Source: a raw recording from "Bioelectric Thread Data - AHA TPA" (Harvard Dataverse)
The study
The authors make fibrin threads seeded with human iPSC-derived cardiomyocytes (WTC-GCaMP6f line), meant to carry excitation between pieces of heart tissue, and optically map them in culture and in a perfused rat heart.

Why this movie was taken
It is one of repeated, non-independent trials, paced and unpaced, on one preparation: two linear engineered heart tissues (upright bars) bridged by a thread (crossbar), day 2 of coupling. The trigger channel shows no stimuli here. Left panel: raw fluorescence (voltage dye di-4-ANEPPS, gamma 0.7). Right: -dF/F, 0-5%, black-purple-orange-pale yellow; the dye dims on depolarisation, so bright means depolarised. Each frame averages 30 ms of 1 ms frames, so fast conduction is blurred; 546 frames cover the whole recording, 0-16.38 s, but only about 273 are distinct in this file. The right panel uses a running 2 s resting baseline, light smoothing and damping in dim areas. Scale is unknown. Motion is uncorrected and use of a contraction blocker is not recorded: flicker at edges may be movement, and glow beside tissue scattered light.

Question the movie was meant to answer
Without pacing, is there electrical activity in either tissue or the thread, and if so, where and when?

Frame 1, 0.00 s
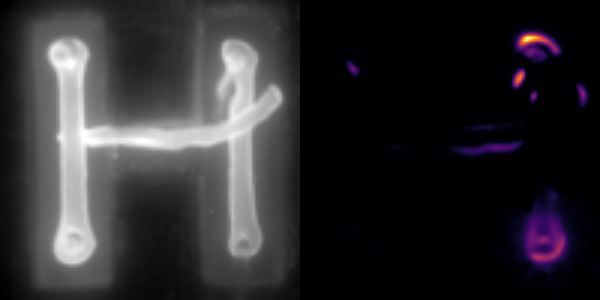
Two bars of engineered heart tissue lie parallel, bridged by a fibrin thread seeded with human iPSC-derived cardiomyocytes; the thread meets the left bar and crosses the right one, its free end projecting beyond. In cardiac tissue generally, sodium current drives the upstroke in most cells, calcium current sustains the plateau and triggers contraction, and gap junctions pass current to the next cell. iPSC-derived cardiomyocytes often remain immature enough to fire spontaneously, so either bar, or the thread, could act as pacemaker. With no stimuli, the recording asks which parts fire by themselves. Whether two days of contact have let cells couple across the junctions would show as activity in one part reliably following another.

At the start, the right tissue is probably partway through a beat or relaxing from one: its lower end carries a broad, modest dye signal, the best candidate here for depolarised membrane. The crescents around its upper end and the narrow bands along the thread's margins hug edges, so they fit tissue being displaced by contraction better than voltage. The left tissue is almost entirely dark, so apparently at rest. The thread's interior is dark too, so this frame gives no evidence that it is conducting.

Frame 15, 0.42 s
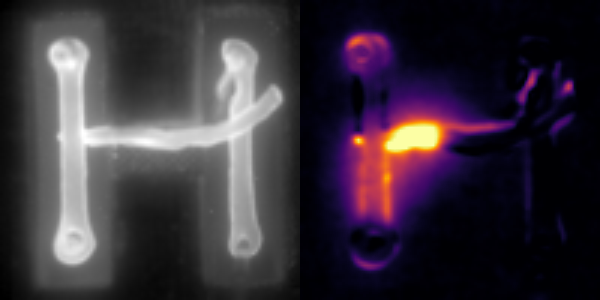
The left tissue fires without a stimulus, and the excitation then enters the thread. Its upper shaft depolarises first, from about 0.1 s, so the pacemaker site probably lies there. The signal then spreads both ways, down past the thread junction by about 0.25 s and up into the upper end, while the lowest end is still mostly dark now. This stepwise spread fits depolarised cells passing current through gap junctions to resting neighbours.

The thread's left end lights at about 0.27–0.30 s, within roughly 0.05 s of the adjoining tissue, and its front has since advanced to nearly halfway across. That order suggests left-to-thread coupling, with little delay at the contact on this passage; one beat cannot exclude coincidence. The upper shaft is already dimming, from repolarisation, movement, or both.

The right tissue's lower-end signal faded within about 0.15 s, consistent with a beat ending. Its interior now looks quiet; its remaining edge flicker resembles motion.

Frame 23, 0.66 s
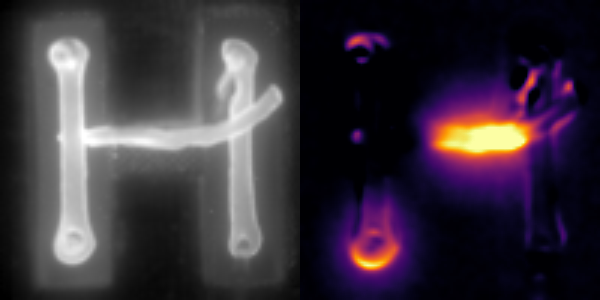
The action potential now runs along the thread as a travelling wave, with repolarisation following depolarisation. The front advances from nearly halfway across at 0.42 s to the right tissue's near edge by about 0.63 s, at a fairly steady pace. The left end recovers from about 0.51 s, and by 0.66 s the depolarised stretch covers only the right part of the span. This ordered passage through the thread's full width fits cell-to-cell conduction better than movement, though contraction may add to the signal. Each site stays depolarised for roughly 0.2 s, probably until potassium currents outweigh the calcium current.

In the left tissue, the lower end depolarises last, around 0.51–0.57 s, while the shaft recovers from above downward. This favours repolarisation as the main cause of the earlier dimming.

The right tissue has not fired: its interior remains dark, and only edge signals persist. The front has just arrived, so this could be delay, block, absent coupling or refractoriness after its earlier beat.

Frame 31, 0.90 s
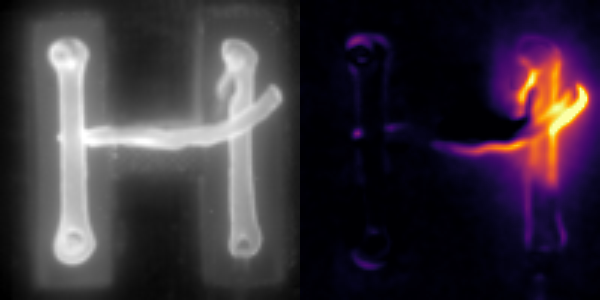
The right tissue now fires, apparently driven by the thread, so the missing response at 0.66 s was delay rather than block. The wave moves onto the crossing by about 0.75 s and reaches the thread's free tip by 0.81–0.87 s. From about 0.78 s, the right tissue depolarises outward from that crossing, up toward its upper end and down the shaft by 0.90 s; its lower end still shows only edge signal. Activation starting where thread and tissue touch favours current passing through new cell contacts over an independent beat, though one beat cannot prove it. Light scattered from the thread may add signal near the crossing, but hardly explains the spread along the shaft.

Behind the wave, the thread's span recovers from left to right. The narrow band lingering along its lower margin, beside a dark upper side, is more likely contraction-related displacement than prolonged depolarisation. The left tissue's lower end recovers by about 0.87 s, leaving that tissue largely at rest.

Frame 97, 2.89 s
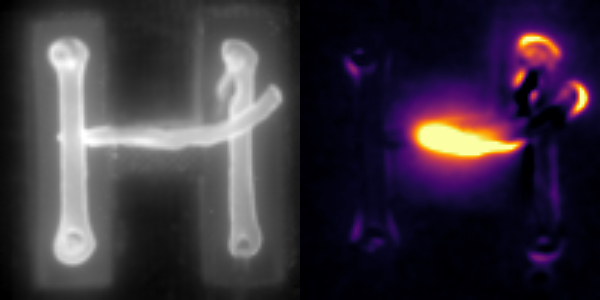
The right tissue now appears to start a beat of its own and sends it back into the thread, reversing the earlier direction. The earlier beat first runs to completion: the right tissue's lower end is depolarised at 1.23 s, after its shaft has recovered, and all parts are largely quiet by 1.56 s. A faint patch in the right tissue's lower shaft at 2.22 s may mark the new origin. By 2.55 s that shaft and the crossing are depolarised while the left tissue is dark, so the left tissue did not drive this beat.

At 2.89 s the right shaft has mostly recovered and the thread's span is strongly depolarised, with a blunt leading edge toward the left tissue and a tapering tail behind. This order favours right-to-left conduction, though independent thread firing is not excluded. So the preparation probably has competing pacemakers. The left tissue has not yet responded; arrival may simply be pending. Crescents at the right upper end and thread tip probably include contraction.

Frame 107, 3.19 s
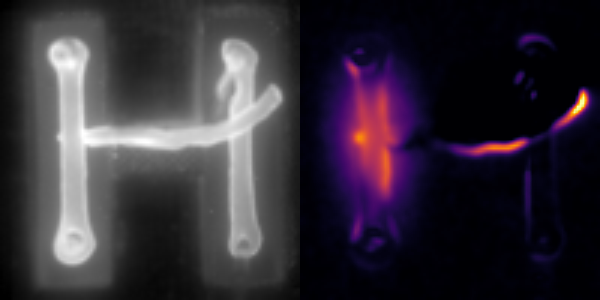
The thread now drives the left tissue, completing conduction from right to left, so this preparation can probably pass excitation in both directions. The wavefront reaches the left junction by about 2.97 s. A small spot on the far side of the left tissue, level with the thread, appears at 3.04 s; it may be thread cells at the small nub there. The shaft just above and below the junction depolarises by 3.05–3.10 s, and excitation spreads up and down most of the shaft by 3.19 s, with the extreme ends showing only edge signal. The first beat began in the upper shaft; starting at the junction this time favours a driven response over local pacemaking.

Traced back along the shaft, the outward wave left the junction only about 0.05 s after the thread's end fired, although glow from the thread blurs the start. A thin thread exciting a larger resting tissue is an expansion, a geometry generally prone to conduction block (PMC4217357), yet here it passes with little hold-up. The contacts probably supply enough current.

The thread repolarises behind the wave, and its left end is dark by 3.19 s. The narrow lower-margin band and bright tip persist with little movement, fitting displacement better than a second wave.

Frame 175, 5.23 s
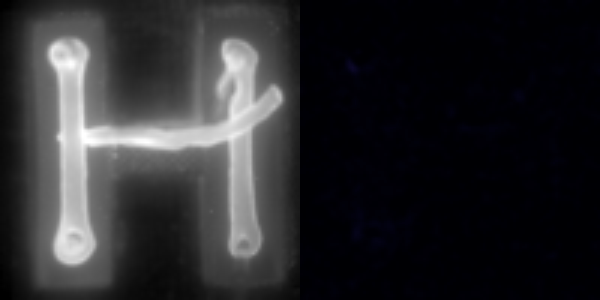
The right-initiated beat finishes, and the whole preparation then rests. In the left tissue, both ends carry strong signal at 3.52 s while the shaft has largely recovered, as expected if excitation spread outward from the thread junction and reached the ends last. Their sharp outer crescents probably include contraction, but the surrounding glow suggests real depolarisation too. By 3.88 s only rims remain.

No wave returns through the thread. The left tissue's beat probably met thread cells still refractory from the outgoing wave. The thread's remaining signal moves from its lower to its upper margin by 3.52 s, then fades in place by about 4.54 s, which fits slow mechanical relaxation. The nub's spot outlasts the shaft's signal, so movement probably contributes there, weakening its reading as early excitation.

By 4.90–5.23 s both tissues and thread are electrically quiet. Spontaneous firing is therefore intermittent, perhaps because pacemaker cells are still depolarising slowly towards threshold, below what this map resolves.

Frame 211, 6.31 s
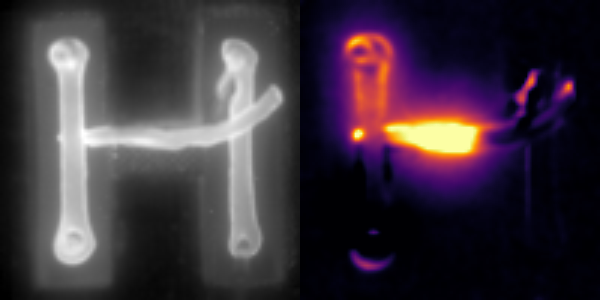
The left tissue starts the next beat, this time near its lower end rather than in the upper shaft as in the first beat, so its pacemaker site probably shifts between beats. The lowest shaft fires first, at about 5.8 s, and the end itself fills by about 5.9 s. By 5.95 s the lower half is depolarised up to just below the thread junction. The tissue beside the junction fires at about 6.0 s, but the thread's left end only about 0.1 s later, a longer hold-up than when the wave came from above. By 6.31 s excitation fills the upper shaft and end while the lower half has recovered.

A faint signal grows around the lower end from about 5.41 s. It could include slow pacemaker depolarisation, but its edge-hugging shape fits gradual displacement or baseline drift as well. Diffuse shaft glow at 5.77 s is a better sign of firing.

The thread again conducts rightward, its front nearly two-thirds across. Its earlier upper-margin band precedes the wave, so the thread is probably being tugged. The nub brightens slightly before the thread's left end and as strongly, supporting thread cells there. The right tissue shows only edge movement and has not fired.

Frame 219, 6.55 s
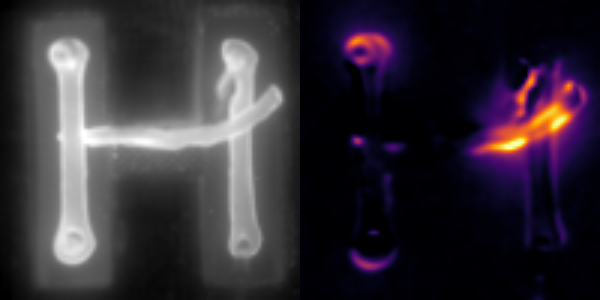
The thread carries the left-initiated wave to the right tissue and onto the crossing, but the right tissue has not clearly answered yet. The front reaches that tissue's near edge by about 6.43 s and passes onto the crossing at almost undiminished pace, then occupies much of the free tip by 6.52–6.55 s. What falls at the crossing is the size of the thread's signal rather than the speed of its front. Resting tissue beneath may draw current from the thread cells and blunt their depolarisation, though unresponsive fluorescence from the tissue below would also dilute it.

The right shaft's interior stays dark. Faint glow above the crossing could be early activation or scattered light.

Behind the front, the thread repolarises in order from the left; the remaining lower-margin streak probably includes contraction. The left tissue's upper shaft recovers from the junction upward, leaving its upper end last, which supports the lower-end origin.

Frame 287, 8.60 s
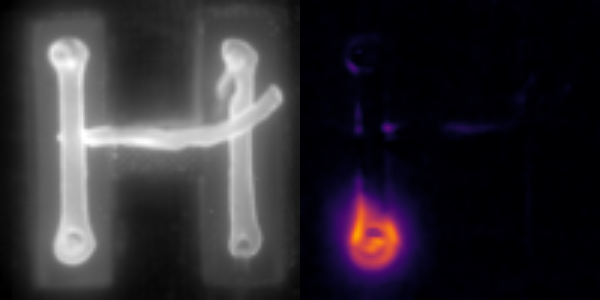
The right tissue did answer the thread, completing a second left-to-right passage. By 6.88 s its upper end and lower shaft are depolarised, while the shaft just below the crossing is weaker, as expected if excitation left the crossing and that stretch is already recovering. Repeating the first beat's sequence makes coupling through the thread more convincing than coincidence. By 7.24 s most of the right tissue has repolarised. The thread's band has switched from lower to upper margin and fades there by 7.90 s, which fits relaxation rather than a returning wave.

After a largely quiet pause, the left tissue fires again from its lower end, about 2.7 s after the last beat. The end itself now fires first, from about 8.45 s, before the lowest shaft, so the leading cells have probably shifted slightly within the same region. Faint signal reappears there at 8.27 s, as before the last beat. Slow pacemaker depolarisation is possible, but similar patches at 7.24 s, after that beat, keep displacement or baseline drift plausible. At 8.60 s depolarisation stops well below the thread junction. The thread's faint upper-margin band is probably a tug from the contracting left tissue, not conduction.

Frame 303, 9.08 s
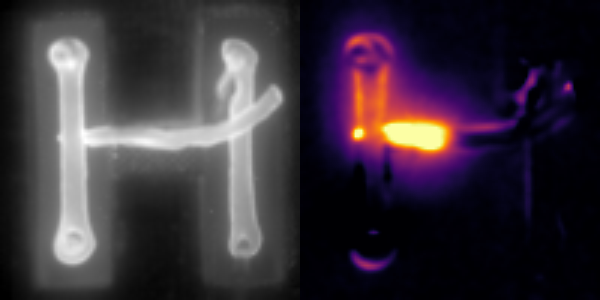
The lower end's beat now climbs the whole left tissue and captures the thread, the third left-to-right entry. Excitation runs up the shaft at a fairly steady pace, reaches the junction by about 8.84 s and fills the upper shaft and end by 9.08 s, while the lower half repolarises behind it. The tissue wave passes the junction level without an obvious pause, yet the thread's left end is strongly depolarised only by 8.99 s. So the roughly 0.1 s hold-up probably belongs to the tissue-thread contact, not to slow conduction in the tissue.

The nub brightens strongly by 8.93 s, slightly before the thread's main body. If it holds thread cells, their small mass might charge sooner, though movement also contributes.

Once captured, the thread conducts freely, its front about two-fifths across. Beyond it, paired bright and dark margins, with flicker on the right tissue's edges, suggest that the pull of contraction travels ahead of the wave; the right tissue has not fired.

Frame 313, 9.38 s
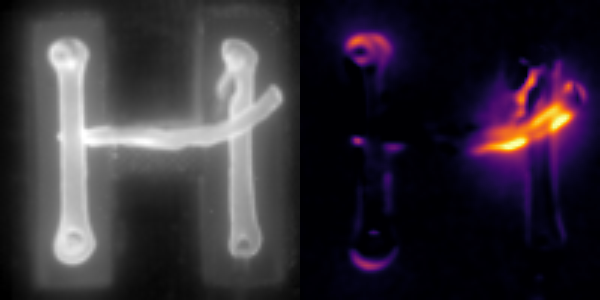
The thread carries the third left-initiated wave to the right tissue, which has not clearly answered yet. The front moves from two-fifths across to that tissue's near edge by about 9.25 s and goes straight on over the crossing, taking much of the free tip by 9.38 s. As in the previous beat, the thread's signal weakens over the crossing without its front stalling, so thread cells there still excite one another promptly while resting tissue lies beneath.

The thread's left end repolarises first and recovery then moves rightward in order. Each stretch stays depolarised for about 0.2–0.25 s, including the part nearest the crossing, so contact with the unexcited tissue does not visibly shorten the thread cells' action potential. This uniform recovery helps the wave leave one clean trail of recovering cells behind it.

The left tissue's shaft recovers upward from the junction, its upper end last, consistent with the lower-end origin. The right shaft's interior remains dark; its edge lines probably reflect pulling, and the glow above the crossing could be scatter.

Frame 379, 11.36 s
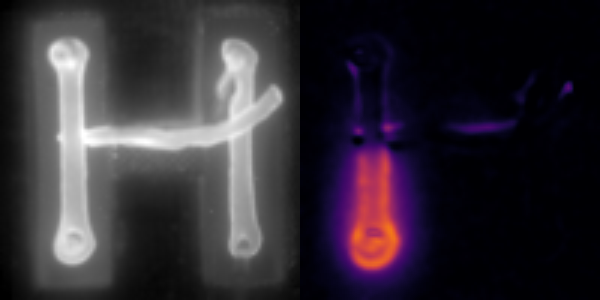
The right tissue answers the thread again, completing a third left-to-right passage. At 9.71 s its upper end and lower shaft are depolarised, with weaker signal just below the crossing, matching the previous driven beat. The interior has largely repolarised by 10.04 s. The thread's band again switches from lower to upper margin and fades by 11.03 s, as expected of relaxation.

The left tissue's lower region then fires a third consecutive beat, led this time by the lowest shaft at about 11.2 s, with the end filling just after; depolarisation reaches just below the junction by 11.36 s. Beats from this region come about 2.7 s apart, so it is probably the dominant pacemaker now. Its faint patches weaken by 10.70 s and regrow by 11.03 s. Regrowth before each of these beats fits slow pacemaker depolarisation, but their edge-bound shape still allows baseline drift.

The right tissue, which earlier fired alone about 1.5 s after being driven, stays silent for longer here, so its pacemaker is irregular or perhaps suppressed by repeated driving. The thread's renewed margin band is probably a tug; it has not conducted yet.

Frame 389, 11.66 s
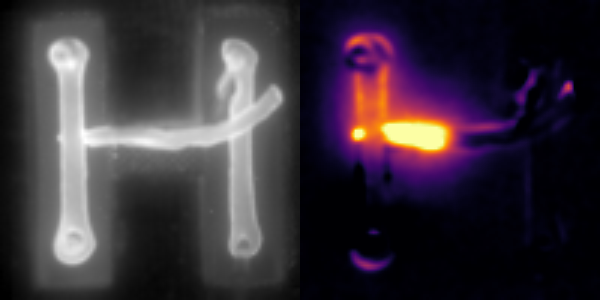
The left tissue captures the thread again, the fourth left-to-right entry. Its own wave climbs past the junction at an even pace, level with the thread by about 11.40 s, then up most of the upper shaft by 11.60 s and into the upper end by 11.66 s. The thread's attachment does not visibly slow the tissue, so resting thread cells probably draw too little current from this much larger mass to matter.

The contact and nub brighten by about 11.45 s, and the thread's left end depolarises strongly by 11.51–11.57 s, roughly 0.1 s after the tissue beside it and almost together with the shaft above. The hold-up therefore again sits at the contact itself. The thread then conducts freely, its front about two-fifths across by 11.66 s.

The left tissue's lower half repolarises from about 11.51 s, and its remaining end crescent probably reflects displacement. Ahead of the wave, the right tissue and thread show edge signals that fit pulling; the right tissue has not fired.

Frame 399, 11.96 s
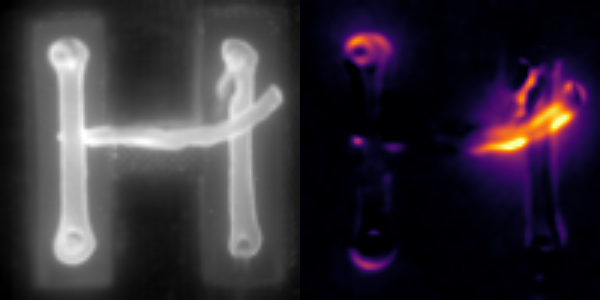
The thread delivers a fourth left-initiated wave to the right tissue, which has not clearly answered yet. The front reaches that tissue's near edge by about 11.83 s, continues over the crossing and occupies much of the free tip by 11.96 s. From depolarisation of the thread's left end to this edge takes about 0.3 s, as in the earlier left-to-right beats. That steadiness suggests that thread cells recover excitability fully between beats about 2.7 s apart.

Behind the front, the thread repolarises in order from its left end. The remaining lower-margin streak probably includes contraction, as before. The left tissue's upper shaft recovers from the junction upward, leaving only its upper end bright.

The right shaft's interior is still dark. The small flap beside its upper part brightens before the crossing does, so it is probably being pulled rather than excited by the thread.

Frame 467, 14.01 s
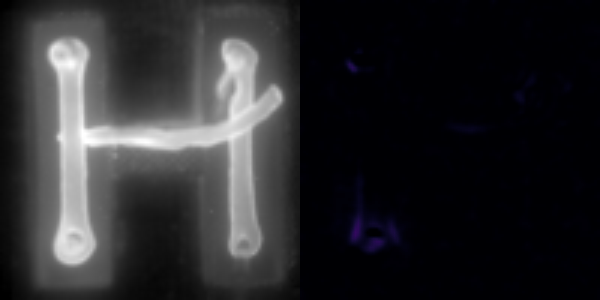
The right tissue answers the thread a fourth time, so every left-initiated beat seen so far has crossed the whole preparation. At 12.29 s its upper end and lower shaft are depolarised, with weaker signal just below the crossing, as in earlier driven beats. By 12.65 s the interior has almost fully repolarised. The thread's band again shifts from lower to upper margin and fades in place by 13.68 s, consistent with relaxation rather than a returning wave.

Both tissues and thread then rest. The right tissue again passes the roughly 1.5 s after which it once fired alone, so its own pacemaker remains unreliable.

At 14.01 s faint patches return around the left tissue's lower end, having vanished by 13.31 s; from the earlier rhythm, its next beat is due about now. Slow pacemaker depolarisation remains possible, but faint edges reappear simultaneously at that tissue's upper end and on the thread's upper margin, favouring slight displacement or baseline drift. No propagated beat is visible yet.

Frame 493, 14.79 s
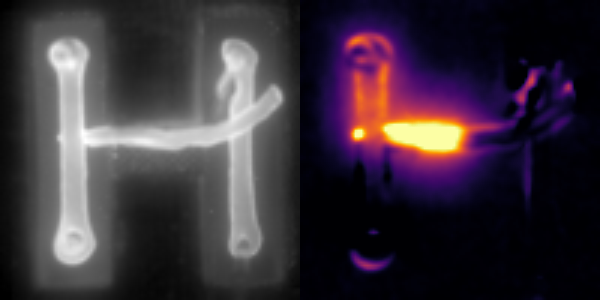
The left tissue's lower end fires a fourth consecutive beat and captures the thread, the fifth left-to-right entry seen. Its front reaches just below the junction about 3.1 s after the equivalent point in the last beat, so this pacemaker is dominant but a little irregular.

The lower end's faint patches strengthen until 14.28 s, when glow enters the shaft's interior, a better sign of firing. Slow pacemaker depolarisation may lead into the beat, but the thread's upper-margin band grows in parallel, so movement or drift still contributes.

Excitation climbs the shaft evenly, passes the junction at about 14.51 s without slowing and fills about half the upper shaft by 14.67 s. The thread's left end follows at about 14.61 s, again roughly 0.1 s after the tissue beside it, so the tissue conducts steadily while the contact holds the thread back.

The nub and thread's left end are strongly depolarised by 14.67 s, and the thread's front is about halfway across by 14.79 s. The left tissue's lower half has repolarised; the right tissue shows only edge signals that fit pulling.

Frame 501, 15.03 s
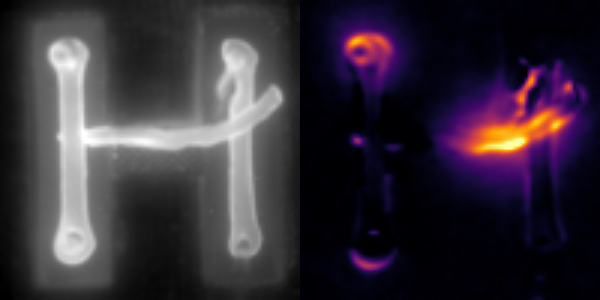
The thread carries the fifth left-initiated wave onto the right tissue, which has not clearly answered yet. The front travels from halfway across to that tissue's near edge by about 14.93 s, continues over the crossing and takes much of the free tip by 15.00–15.06 s. The left end-to-edge time is again about 0.3 s, so the thread conducts reproducibly from beat to beat.

Behind the front, the thread repolarises in order from its left end, each stretch after about 0.2–0.25 s. The signal over the crossing is weaker but lasts as long as elsewhere, so the resting tissue beneath may blunt the thread cells' response without hastening their recovery. The stretch nearest the crossing stays brightest along its lower margin, where contraction probably contributes.

The left tissue's upper shaft recovers from the junction upward, leaving its upper end last. The right shaft shows only faint edge lines, consistent with pulling.

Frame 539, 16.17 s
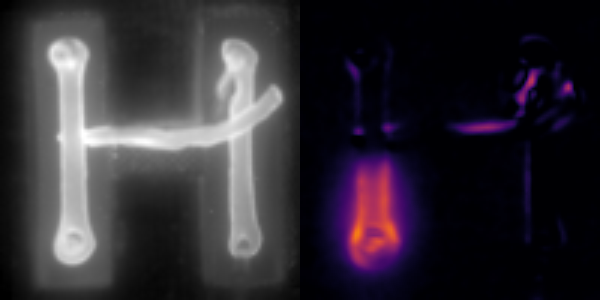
The right tissue answers the thread a fifth time, and then the left tissue's lower region fires unusually early. At 15.21 s the right tissue is depolarised around the crossing, up most of its upper shaft and down to a distinct front in mid-shaft. By 15.42 s both ends are involved while the stretch below the crossing recovers. Outward spread from the contact supports a thread-driven response. Most of the interior has recovered by 15.60 s; the remaining thread bands and tip crescent fit relaxation.

The left tissue's lowest shaft fires at about 16.05 s, just before the end below it, and the lower half is depolarised to just below the junction at 16.17 s. That is only about 1.75 s after the same point in the last beat, against roughly 2.7–3.1 s before. No returning thread wave precedes it, so this is probably local pacemaker irregularity, perhaps a calcium-driven afterdepolarisation. The lower end's faint patches reappear by 15.42 s but grow little before firing, weakening the idea that they show slow pacemaker depolarisation. The thread has not yet been captured.

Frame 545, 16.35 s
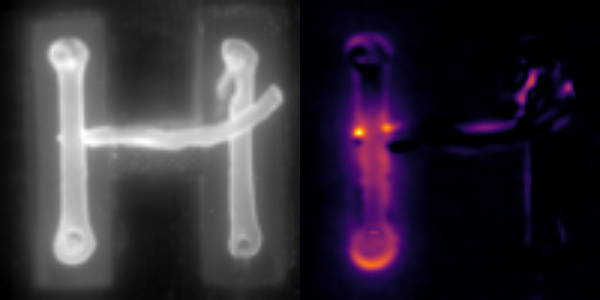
The left tissue's early beat now passes the junction but has not yet clearly captured the thread. Its front is just below the junction by about 16.20 s and above it by about 16.30 s, the same pace as in earlier beats, so the tissue shows no sign of incomplete recovery after the short interval.

The nub and upper side of the contact brighten steadily from 16.26 s, probably as thread cells there start to depolarise, with movement contributing. In earlier beats the thread's left end followed the tissue by roughly 0.1 s, so its entry would be due only about now; absence of a thread wave here does not show block. The thread's margins and the left tissue's upper-end crescent fit pulling ahead of the wave; the right tissue has not fired.

The lower shaft begins repolarising by about 16.32 s. The lowest rim filled only by 16.16–16.20 s, after the shaft, so this beat probably began where the lower end meets the shaft. With the recording almost over, capture remains unresolved.

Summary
Cardiomyocytes in both tissues and the thread behave as one joined excitable network: depolarised cells probably excite resting neighbours through gap junctions, and a spontaneous beat in one tissue can cross to the other. The left tissue's upper shaft fired at about 0.1 s. Its wave entered the thread by 0.3 s, reached the right tissue by 0.65 s and was followed by right-tissue firing from about 0.78 s. The right tissue's lower shaft then started a beat (about 2.25 s) that entered the thread at about 2.6 s, ran left and was followed by left-tissue activation at about 3.0 s. After a pause, the left tissue's lower region dominated, firing around 5.8, 8.45, 11.2 and 14.3 s. Each wave took about 0.3 s between the thread's left end and the right tissue's near edge, in either direction, and each rightward wave preceded a right-tissue response (from about 6.6, 9.4, 12.0 and 15.1 s). The last beat came early, at about 16.05 s, and had not clearly captured the thread when recording ended. Bands along the thread's margins and crescents at tissue ends coincide with small displacements and probably reflect contraction.

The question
The movie answers this clearly for activity and partly for its cause. Without pacing, both tissues and the thread are electrically active. The left tissue started six beats (about 0.1, 5.8, 8.45, 11.2, 14.3 and 16.05 s) and the right probably one (2.25 s). The thread carried five waves rightward (about 0.3–0.65, 6.1–6.45, 8.9–9.3, 11.5–11.85 and 14.6–14.95 s) and one leftward (2.6–2.95 s). The repeated order favours coupling, as do two other unpaced trials of this preparation, in which every fully recorded left beat crossed. The single reverse passage could still be chance. Right-tissue activity at 0 s looks like the end of a thread-driven beat, but its origin is unseen, and the last beat's crossing is unresolved; in one of those trials beats about 0.9 s apart still crossed, so block is not expected. Movement makes edge signals unreliable.

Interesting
1. The hold-up at the contacts depends on direction. Tissue-to-thread entry took about 0.12 s in the four upward left beats and about 0.15 s from the right tissue, but thread-to-tissue entry took only about 0.05 s on the left and 0.09 s on the right; neither tissue nor thread slowed as its wave passed a contact. Expansion from a thin strand into a large tissue is the geometry generally prone to block (PMC4217357), so simple source–sink loading does not explain this; few or poorly excitable cells at the thread's surface might. I am fairly sure of the left-to-thread delay, less of the rest, because there is one reverse passage and 30 ms steps. Test with 1 ms maps under a contraction blocker, connexin-43 staining, and pacing from each side at rising rates.

2. The left pacemaker moved from the upper shaft to the lower region after the right-driven beat, wandered there between the end and the lowest shaft, then fired early at 16.05 s. Competing sites or calcium-driven firing are possible. The wandering is fairly certain and recurs in the other trials; its cause is unknown. Test with longer recordings, simultaneous calcium and voltage mapping, and HCN or ryanodine-receptor inhibitors.

3. The nub on the left tissue's far side brightens with, or slightly before, the thread's left end, and in upward beats as strongly as the thread. Thread cells may extend across or through the tissue. I am unsure, because movement contributes. Test with pre-labelled thread cells and sectioning.

